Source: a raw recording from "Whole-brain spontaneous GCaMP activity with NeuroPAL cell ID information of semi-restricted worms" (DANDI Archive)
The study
The authors image nearly all head neurons of young adult C. elegans in 3D, with no stimulus, to record how spontaneous activity is distributed over identified neurons. Worms are held semi-restricted in a microfluidic device, so they may still move. Neurons are identified from NeuroPAL colours in a separate image, not shown here.

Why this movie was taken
It is one of many similar recordings from different animals, not chosen for what it shows, and may be uneventful. Animal 230928_04, strain KDK92, cultivated at 20 °C. Left panel: GCaMP in neuronal nuclei, brighter when calcium rises. Right panel: the same field in TagRFP-T, a calcium-insensitive reference for nuclear position and movement. Spinning-disk confocal; each frame is a maximum projection of 25 planes 1.5 µm apart, each plane smoothed, so nuclei at different depths can overlap. Pixels 0.32 µm. The clip has 200 frames over 119.2 s (about 0.6 s apart), raw frames 1028-1227 of 1645; its clock starts at 0 s. Contrast is fixed within each panel (gamma 0.7) and set separately for each. Motion and bleaching are not corrected; the view may be rotated or mirrored. Cells are not labelled.

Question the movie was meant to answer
Without a stimulus, does GCaMP brightness change in any head neurons, which ones and when, and can such changes be told apart from movement using the red channel?

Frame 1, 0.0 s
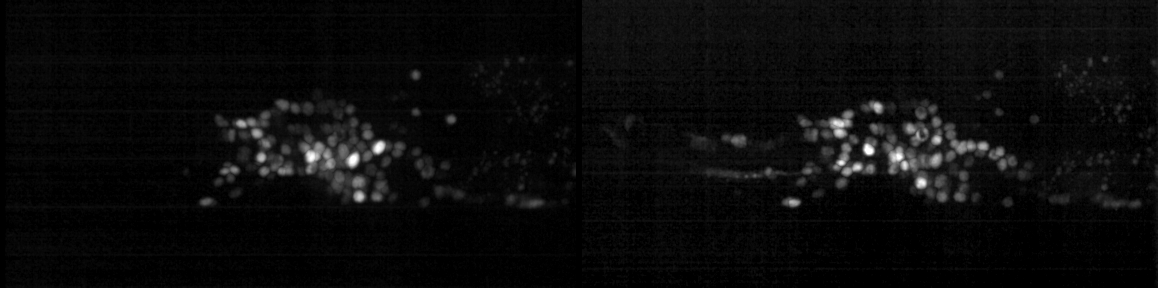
The head ganglia of this young adult worm form a compact brain, with about a hundred neuronal nuclei distinguishable around the unlabelled neuropil of the nerve ring and the pharynx; others are probably hidden behind them in the projection. Sparse fine processes toward one end and granular, probably autofluorescent gut toward the other suggest which way the nose points.

Sensory neurons, interneurons and motor neurons here exchange mostly graded signals through synapses, gap junctions and neuropeptides. Depolarisation opens voltage-gated calcium channels, and the calcium rise reaches the nucleus, where GCaMP reports it with some smoothing and delay. In other whole-brain recordings, groups of neurons change together as the worm's motor command switches between forward and reverse; this experiment asks what such activity looks like here without a stimulus.

At this moment GCaMP differs widely among neurons, and not simply in step with TagRFP-T. A few nuclei in the middle and rear of the main cluster are strong in GCaMP but only moderate in the reference, whereas the brightest TagRFP-T nucleus in the close-up is not among the brightest in GCaMP. The former may hold high calcium, but unequal expression of the two reporters could do the same. One frame cannot separate these; a GCaMP change without a matching TagRFP-T change would. Nor can it show whether the head is moving.

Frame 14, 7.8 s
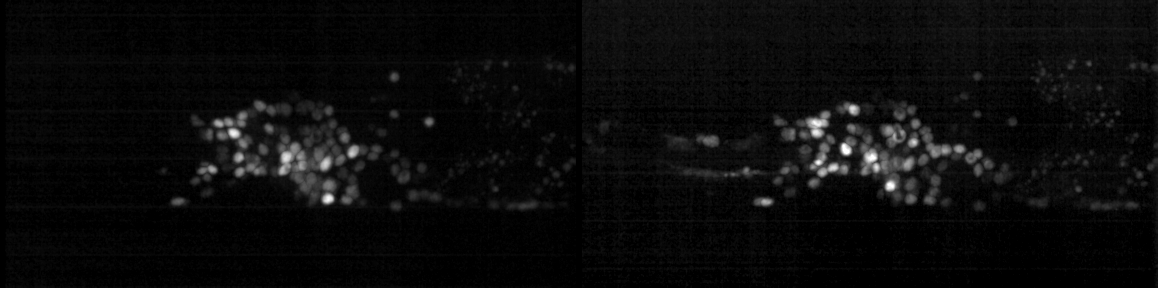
At least three neurons in the middle and rear of the main cluster, among the strongest in GCaMP at the start, lose calcium signal over several seconds. The two rear-middle ones lose about a third of their GCaMP while TagRFP-T falls far less, so a fall in nuclear calcium is more likely than movement or unequal expression. Their calcium channels have probably closed as the cells repolarised, with pumps then clearing calcium and GCaMP lagging behind.

Meanwhile a neuron at the lower edge of the cluster, already fairly bright at the start, climbs for about 5 s and stays high. An upper-front neuron brightens steadily over the whole interval and nearly doubles its GCaMP, with only a small TagRFP-T change. Calcium is therefore redistributing among neurons rather than changing uniformly.

The head also slides noseward by two to three nuclear diameters, with front, middle and lower ganglia moving by similar amounts. The falling cells could be reversal-related interneurons quieting as the worm pushes forward, but without identities, and with passive drift possible, that is a guess.

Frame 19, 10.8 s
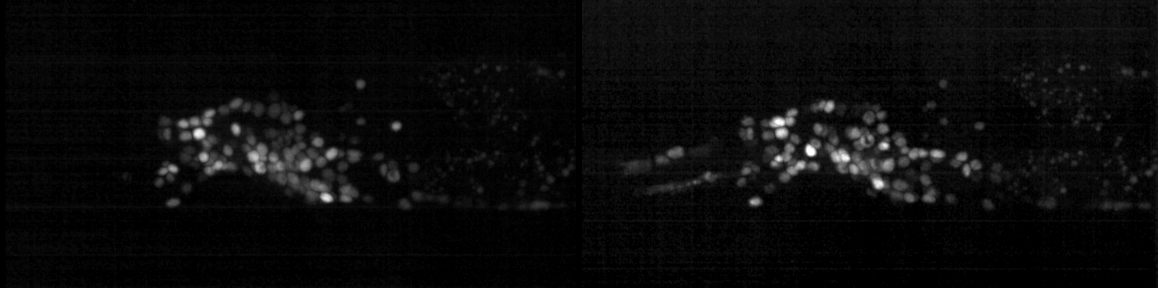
The worm makes a head movement in which its tissue deforms, probably driven by muscle. After a slight pause, the upper ganglia advance noseward by about three nuclear diameters, most of it in one step between 9.6 and 10.2 s. Nuclei along the lower edge, and the isolated one at the front, lag well behind. The processes running toward the nose tilt to the lower side, and the gut advances too. This shear fits a head bend combined with forward displacement: head muscle probably contracts on the lower side while the opposite side relaxes. It weakens the idea of rigid drift, though passive deformation by the channel remains possible.

Calcium moves from the middle neurons toward a front group. A neuron just beneath the upper ganglia, dark until about 6.5 s, rises several-fold between 7 and 11 s, and neurons at the front brighten with it, while TagRFP-T in these cells stays nearly flat. Most of this rise precedes the fast step, so movement is unlikely to create it. The middle and rear-middle neurons that had been falling weaken further; TagRFP-T falls slightly there as nuclei shift, so part of that last dimming may be overlap. The lower-edge neuron stays high in GCaMP, perhaps slightly reduced. No abrupt, cluster-wide calcium change accompanies the step.

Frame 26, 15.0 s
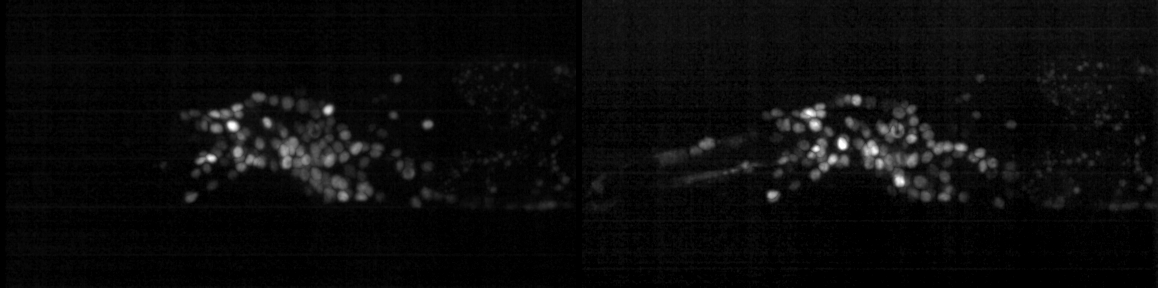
Two neurons change calcium in opposite directions shortly before and while the worm reverses its displacement. An upper-rear neuron of the cluster begins to brighten by about 11 s and rises about threefold by 15.0 s. The lower-edge neuron, high since the start, begins to decline from about 12 s and has lost roughly half its signal by 15.0 s. TagRFP-T shows no comparable change in either place, so both are probably real calcium changes.

After only small wobbles, the head slides rearward by about three nuclear diameters, nearly all after 13.8 s. The upper ganglia move back further than the lower-rear nuclei, so the earlier shear partly unwinds, as expected if the head muscles relax or switch sides while the body pulls back.

Because both neurons start changing one to three seconds before the head turns back, they do not simply follow the movement. This could reflect a switch in motor command, but the cells are unidentified and one coincidence is weak evidence. The middle neurons I guessed were reversal-related show no recovery, which so far weakens that guess. The foremost neurons also brighten, but there TagRFP-T nuclei crowd and brighten too, so overlap may explain it.

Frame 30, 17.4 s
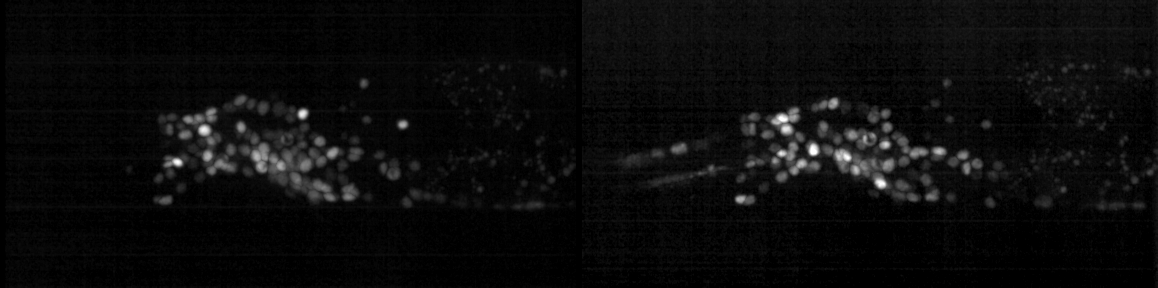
The worm switches back to noseward displacement while the calcium pattern set up around the last turn mostly persists. The head holds nearly still until about 16.2 s, then advances about three nuclear diameters by 17.4 s, fastest in the last step. Upper and lower-front ganglia move together this time, while the lower-rear nuclei and gut travel only about half as far or less, so some shear remains. The front goes slightly further than the rear of the upper cluster, so the head probably extends a little as muscle pushes it forward, though channel drag at the lower rear remains possible.

The upper-rear neuron that brightened before the turn stays high in GCaMP throughout, and the lower-edge neuron dims further. If these cells simply tracked displacement direction, both should now be reverting; slow calcium clearance could hide that, but the motor-command link is weakened. The isolated neuron behind the cluster brightens modestly while its TagRFP-T stays faint, so its calcium has probably risen. The foremost neurons show no clear further change, and their TagRFP-T nuclei are still rearranging.

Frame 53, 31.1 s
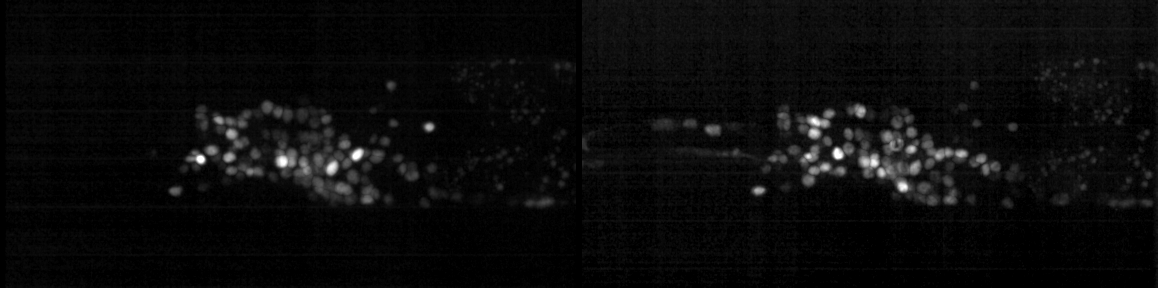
The worm finishes its noseward push and then pulls its upper head back, while the neuron groups exchange activity. The front and the isolated rear neurons advance about three more nuclear diameters by 22.2 s and the upper ganglia only about one, stretching the front ganglia apart as the nose-directed processes swing into line with the body. The front and isolated neurons then move rearward by five to six diameters, fastest after 28.8 s, while lower-rear nuclei retreat only about one. Part of this backing is therefore bending or shear.

One rear-middle neuron brightens from about 17.5 s and is near its maximum by 22 s, before rearward movement begins; the middle neuron and the other rear-middle one follow more slowly. By their place among neighbours, these are the same nuclei that fell in the first seconds. TagRFP-T rises less, so calcium has probably increased. Over the same period the upper-front neuron, the one beneath the upper ganglia and the upper-rear neuron lose their GCaMP, so two groups trade places. This revives my reversal-interneuron guess, because the exchange precedes the pull-back.

A different neuron, among the foremost, brightens early and stays high through both directions. The upper-rear neuron stays dim during the backing, so it does not simply follow rearward displacement.

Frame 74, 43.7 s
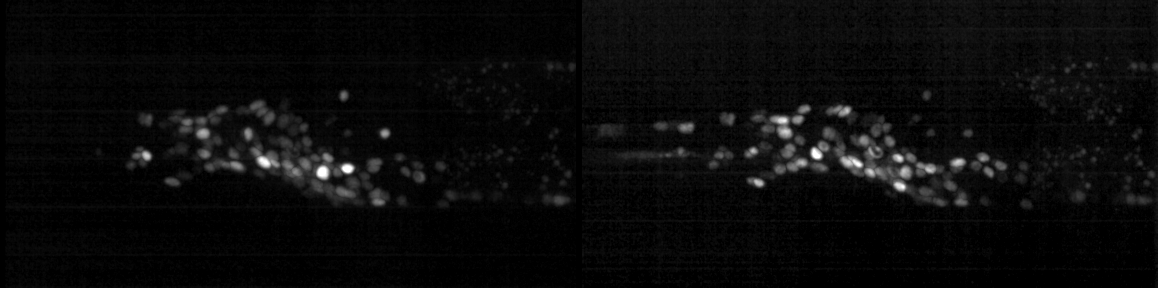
The worm moves noseward again, by shear rather than as a block, and the middle neurons active during the backing stay high. The front advances three to four nuclear diameters and the isolated rear neurons about five by 39.5 s, the upper ganglia about two, while the lower-edge nuclei barely move. The head then holds almost still. Front nuclei spread apart and some elongate along the body axis, so the tissue is being stretched. As around 10 s, unequal muscle contraction on the two sides could do this, though the channel's hold on one side might contribute.

The middle neuron and both rear-middle neurons keep strong GCaMP throughout the advance and pause. Activity outlasting the reversal by several seconds weakens a simple link to rearward movement, and favours a lasting state.

The bright foremost neuron loses most of its GCaMP after about 34 s, and the isolated rear neuron fades slightly at the end. Calcium has probably fallen in the foremost one, although its TagRFP-T also weakens as its neighbours separate. The neuron beneath the upper ganglia, dark since about 24 s, begins to brighten from about 41 s while the head is almost still. TagRFP-T hardly changes there, so a front-group neuron is recovering before any turn is visible.

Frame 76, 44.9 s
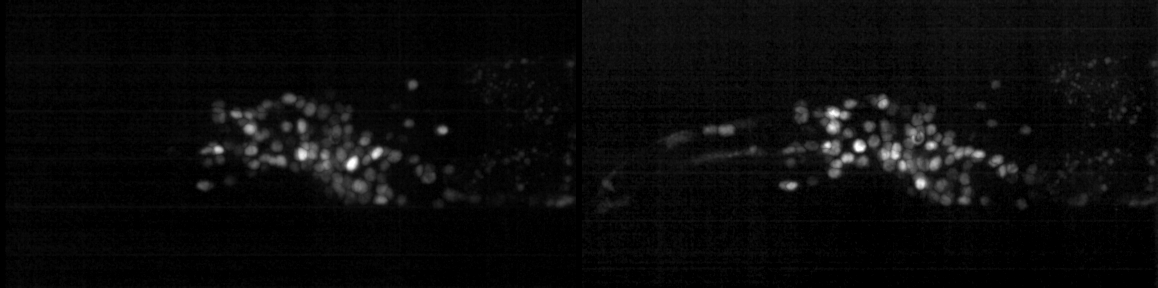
The worm pulls its head back abruptly and bends it, undoing the stretch of the last advance within about 1.2 s. The front ganglia and the isolated rear neurons retreat about five to six nuclear diameters and the upper ganglia about four, roughly two-thirds of it in the second half. The gut moves back less, and the lower-rear neurons hardly at all, so the shear reverses. TagRFP-T nuclei that were elongated become rounder and crowd together, supporting real tissue stretching before. The nose-directed processes now curve toward the lower side, which suggests head-muscle contraction there plus body retraction; elastic recoil may add speed.

No neuron shows a clear new calcium rise with this retreat. The front rear-middle neuron stays high in GCaMP, while its rearmost partner and the middle neuron dim modestly; TagRFP-T dims in proportion in the rearmost one, so motion explains most of that. All were already high before backing began, so they are not simply switched on by it. A rise starting now could still be hidden by GCaMP's lag and slow nuclear calcium entry.

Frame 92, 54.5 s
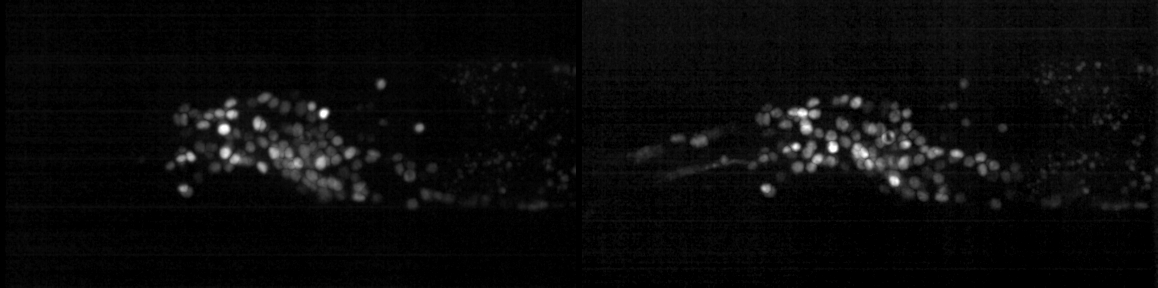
The worm ends its retreat and turns noseward, and around that turn one set of neurons loses calcium while a larger one gains it. The head slips back about one more nuclear diameter by 46.1 s, then advances roughly four, mostly at 47.9-49.7 s and after 52.7 s. The nose-directed processes straighten, so the bend probably relaxes as the body pushes forward.

The middle and rear-middle neurons decline gradually across the whole interval. The rearmost leads and has lost half its signal by about 54 s, and its front partner begins falling at about 47 s, so the decline starts before the advance. Between about 48 and 54 s the upper-rear neuron rises more than fourfold, and at least five front and lower-middle neurons brighten with it. TagRFP-T changes little in comparison, so calcium has probably changed in both groups.

The opposite changes fit a switch in motor command and strengthen my reversal-interneuron guess, although the rear-middle neurons also stayed high through the previous advance. By its place among neighbours, the upper-rear neuron is the one active around 14-17 s; both episodes lie near a turn to noseward movement.

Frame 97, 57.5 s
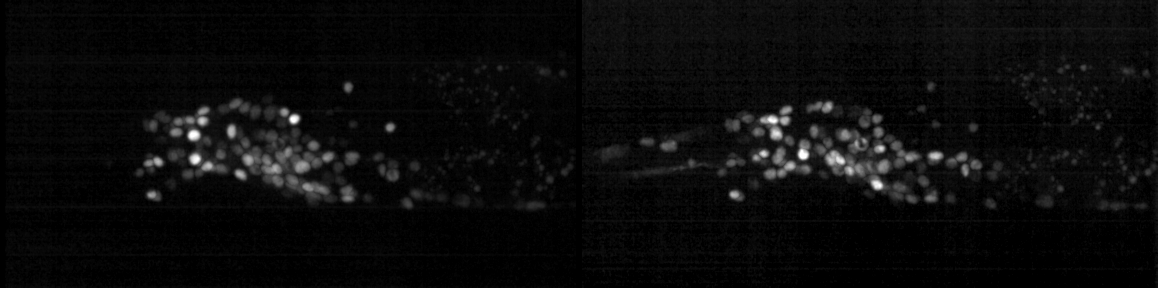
The worm keeps moving noseward while the calcium pattern set up around the last turn deepens. The upper and front ganglia and the isolated rear neurons advance nearly three nuclear diameters, fastest at first and with a brief slowing near 57 s. The lower-rear nuclei move only about one, so shear builds again, as in earlier advances. Unequal muscle contraction on the two sides is probable, but the channel holding the lower side would look similar.

The upper-rear and upper-front neurons stay high in GCaMP, and the rear-middle neurons fall further. This persistence fits a lasting noseward-command state, although slow calcium clearance could contribute and the upper-rear site went quiet during the advance around 20 s.

A second front neuron, just below the first, continues a climb that started around 50 s and becomes one of the brightest in the cluster. TagRFP-T there does not brighten to match, so its calcium has probably risen. Its rise began a second or two after the advance did, so it probably follows the turn rather than starting it, but GCaMP lag makes that order uncertain.

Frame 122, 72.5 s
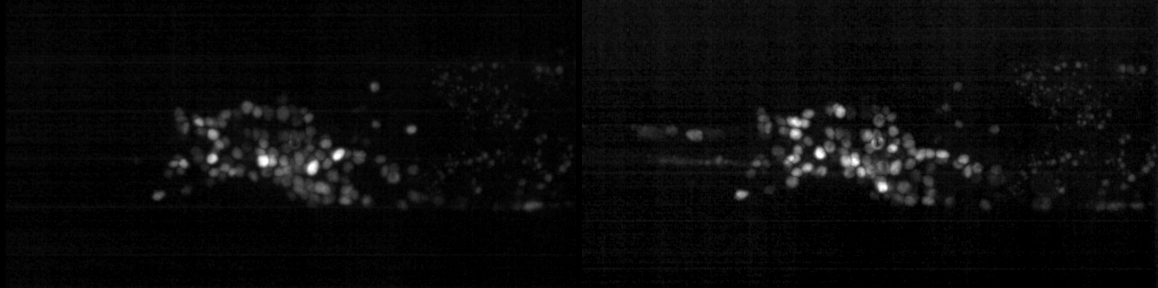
The worm ends its advance and backs up, and the two neuron groups that exchanged activity around 50 s swap back. The upper and front ganglia creep noseward about one nuclear diameter by 62.3 s. The front and isolated rear neurons then retreat about three and the upper ganglia about two, mostly before 67.7 s. The lower edge again hardly moves, so the shear unwinds, and the nose-directed processes come level with the body as the head probably straightens.

The upper-rear neuron loses GCaMP from about 58 s and has halved by 62.3 s, before backing is visible; the upper-front neuron fades from about 61 s. The middle neuron turns upward at about 60 s, and the two rear-middle neurons at about 62 s; all become strong between 65 and 70 s and stay so while the head is almost still. TagRFP-T shows no matching rise, so their calcium has probably increased.

This recurrence of the exchange from about 20 s, again starting before the pull-back, strengthens my reversal-interneuron guess. Again activity outlasts displacement, so it may reflect a persistent command state rather than movement itself. The second front neuron stays fairly bright throughout, so the front group does not switch off as one.

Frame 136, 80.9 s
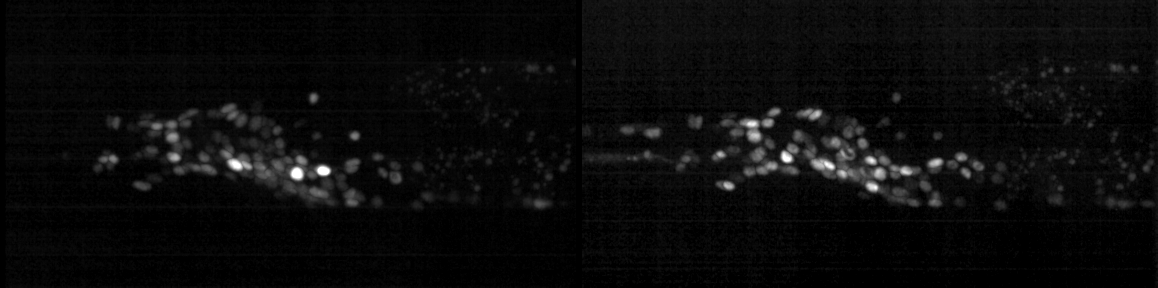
The worm's upper head tissue shears noseward again, but the calcium state that appeared with the last backing persists. The front ganglia and isolated rear neurons advance four to five nuclear diameters and the upper ganglia two to three, mostly between 73.7 and 76.7 s, then creep. The rear-middle neurons move only one or two, and the lower gut edge hardly moves. TagRFP-T nuclei stretch along the body axis and flatten into a slanted band, so the tissue is deforming. Unequal muscle contraction on the two sides could do this, as could channel friction on the lower side.

The middle neuron and both rear-middle neurons stay high in GCaMP. They look slightly brighter from about 76 s, but they are at the top of the display range and TagRFP-T there brightens as well, so a further calcium rise cannot be claimed. The upper-rear neuron shows no recovery.

This repeats the combination seen near 40 s and argues against these neurons following displacement direction. Because one side barely advances, this may be a head bend rather than forward crawling, so head displacement is a poor readout of motor command; a reversal role remains possible but untested.

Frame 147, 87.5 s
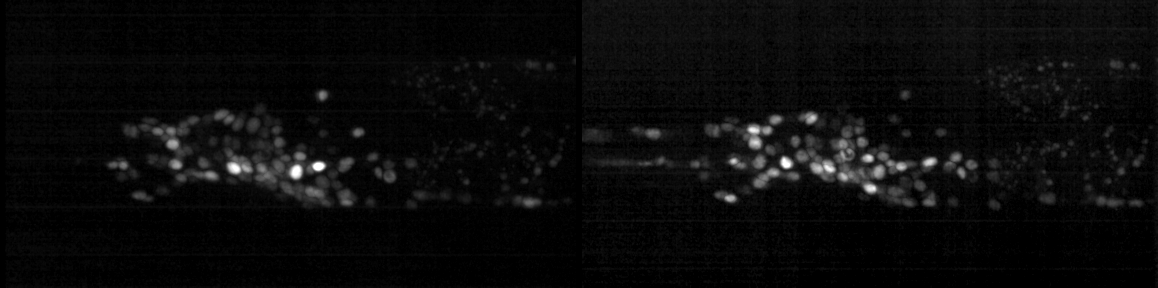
The worm's advance stalls and then gives way to a quick partial retreat, while the neurons already active stay active. The upper ganglia and the isolated rear neuron creep noseward about one nuclear diameter by 83.3 s, hold nearly still until 86.9 s, then drop back about one by 87.5 s. The lower-front nuclei retreat about as far, the rear-middle ones about half as much, and the lower-rear ones hardly at all, so the shear begins to unwind and stretched TagRFP-T nuclei round up. Muscle relaxation or a reversed bend, helped by elastic recoil, probably explains this.

The middle and both rear-middle neurons keep strong GCaMP through the creep, pause and retreat. They were therefore high well before this backing and, as around 44 s, do not switch on with it. This again fits a persistent state better than control of each head displacement.

The upper of the isolated rear neurons becomes modestly brighter in GCaMP from about 85 s while its TagRFP-T stays faint, so its calcium has probably risen, beginning before the retreat.

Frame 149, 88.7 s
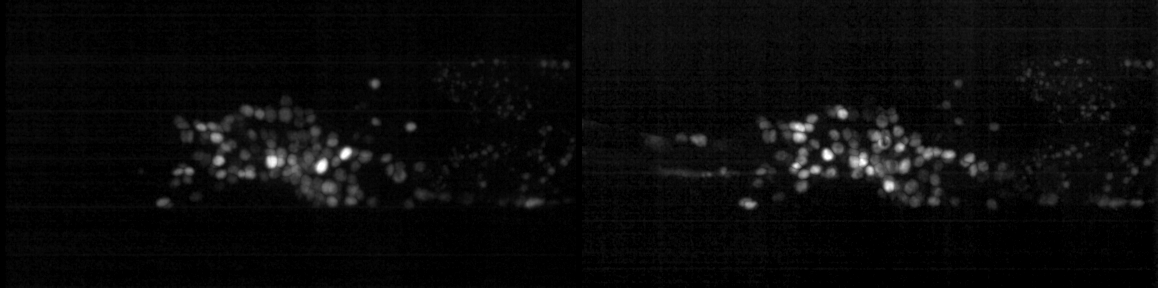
The worm extends the retreat that began just before 87.5 s, releasing most of the remaining stretch in its upper head tissue. The front ganglia and the isolated rear neurons drop back four to five nuclear diameters and the upper ganglia about three, with nearly two-thirds of this before 88.1 s and a slower finish. The lower-front and rear-middle neurons retreat two to three diameters, and the lower-rear nuclei and lower gut edge scarcely move, so the shear unwinds. Elongated TagRFP-T nuclei become rounder and more crowded. The fast start and slowing fit muscle switching sides or a backward pull, assisted by elastic recoil of tissue held at the lower edge.

One neuron begins to change with the retreat. At the lower-rear edge, where a neuron was bright in the first seconds, GCaMP roughly doubles from a dim level while TagRFP-T stays flat, so calcium has probably started to rise there. The two rear-middle neurons and the more anterior middle one keep strong GCaMP. As around 44 s, they were already active before this rapid retreat, which fits a lasting reversal-type state but does not show that they trigger it.

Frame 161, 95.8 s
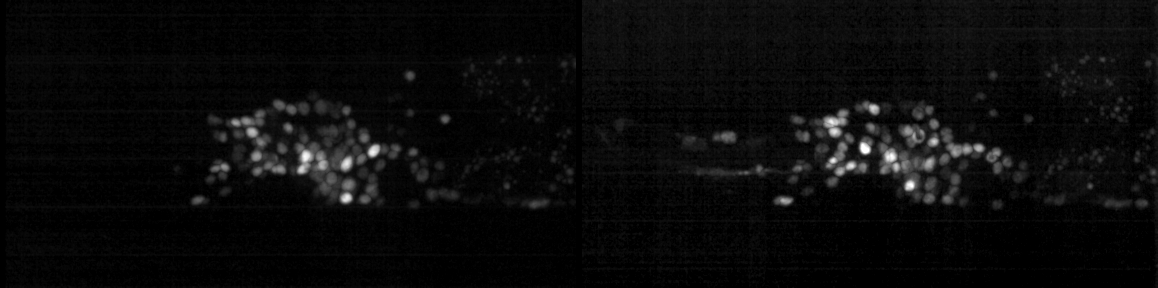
The worm's active neuron group begins to let go while a different pair of neurons switches on. Both rear-middle neurons lose about a fifth of their GCaMP signal, starting around 89-90 s, and the more anterior middle neuron declines least. The neuron at the lower-rear edge, already rising at 88.7 s, climbs to among the strongest by 95.8 s. A second neuron, just below the middle one, rises with it from about 90 s. The TagRFP-T changes are much smaller than the rises, so calcium has probably increased in both. The same two cells were high together in the first seconds.

The head meanwhile slides rearward about three nuclear diameters, slowing after 91 s. Upper and lower-front ganglia move almost together, and the gut follows by about two, so this is closer to whole-head displacement than the earlier shears, through backing or channel sliding.

A fall during rearward movement again argues against simple direction coding. As in the first seconds, the lower-edge rise accompanies the middle group's decline, though then the head moved noseward. In other work, neurons such as RIV and SAAD show raised calcium during turns, which can follow backward movement (PMC10617738); this may be similar, but the cells are unidentified.

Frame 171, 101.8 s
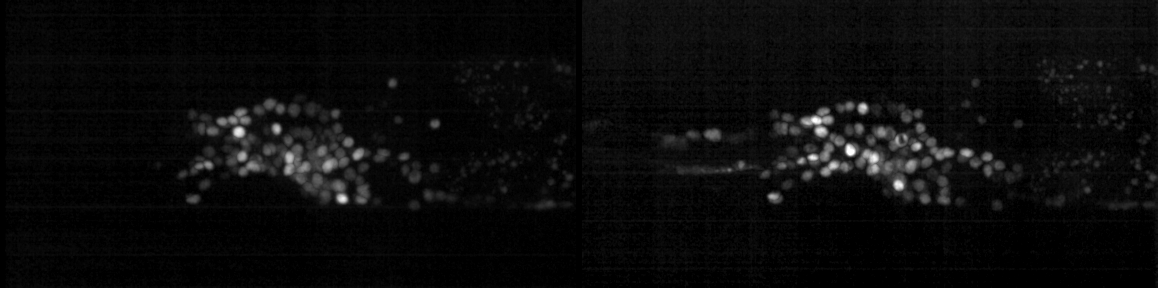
The worm's middle and rear-middle neurons keep shutting down together, and its head starts noseward while they are still falling. Both rear-middle neurons have lost about a third of their 95.8 s signal by 101 s, gradually rather than in one drop, and the more anterior middle neuron fades too. The upper-front neuron and the one beneath the upper ganglia gradually brighten, and the former stands out by 101.8 s, while the lower-rear-edge neuron stays high. TagRFP-T shows no matching changes, and the head is nearly still from 95.8 to 100.6 s, so calcium has probably changed rather than position.

Between 100.6 and 101.8 s, the upper and lower-front ganglia and isolated rear neurons move noseward by a little over one nuclear diameter, while the lower-rear nuclei cover about half as much. This shear again fits unequal head-muscle contraction or channel drag.

The combination of middle neurons falling with lower-edge and front neurons high resembles the first seconds, and the middle-to-front exchange also resembles 50 s. That supports a recurring switch out of a reversal-like state, although the upper-rear neuron active after 50 s has not joined.

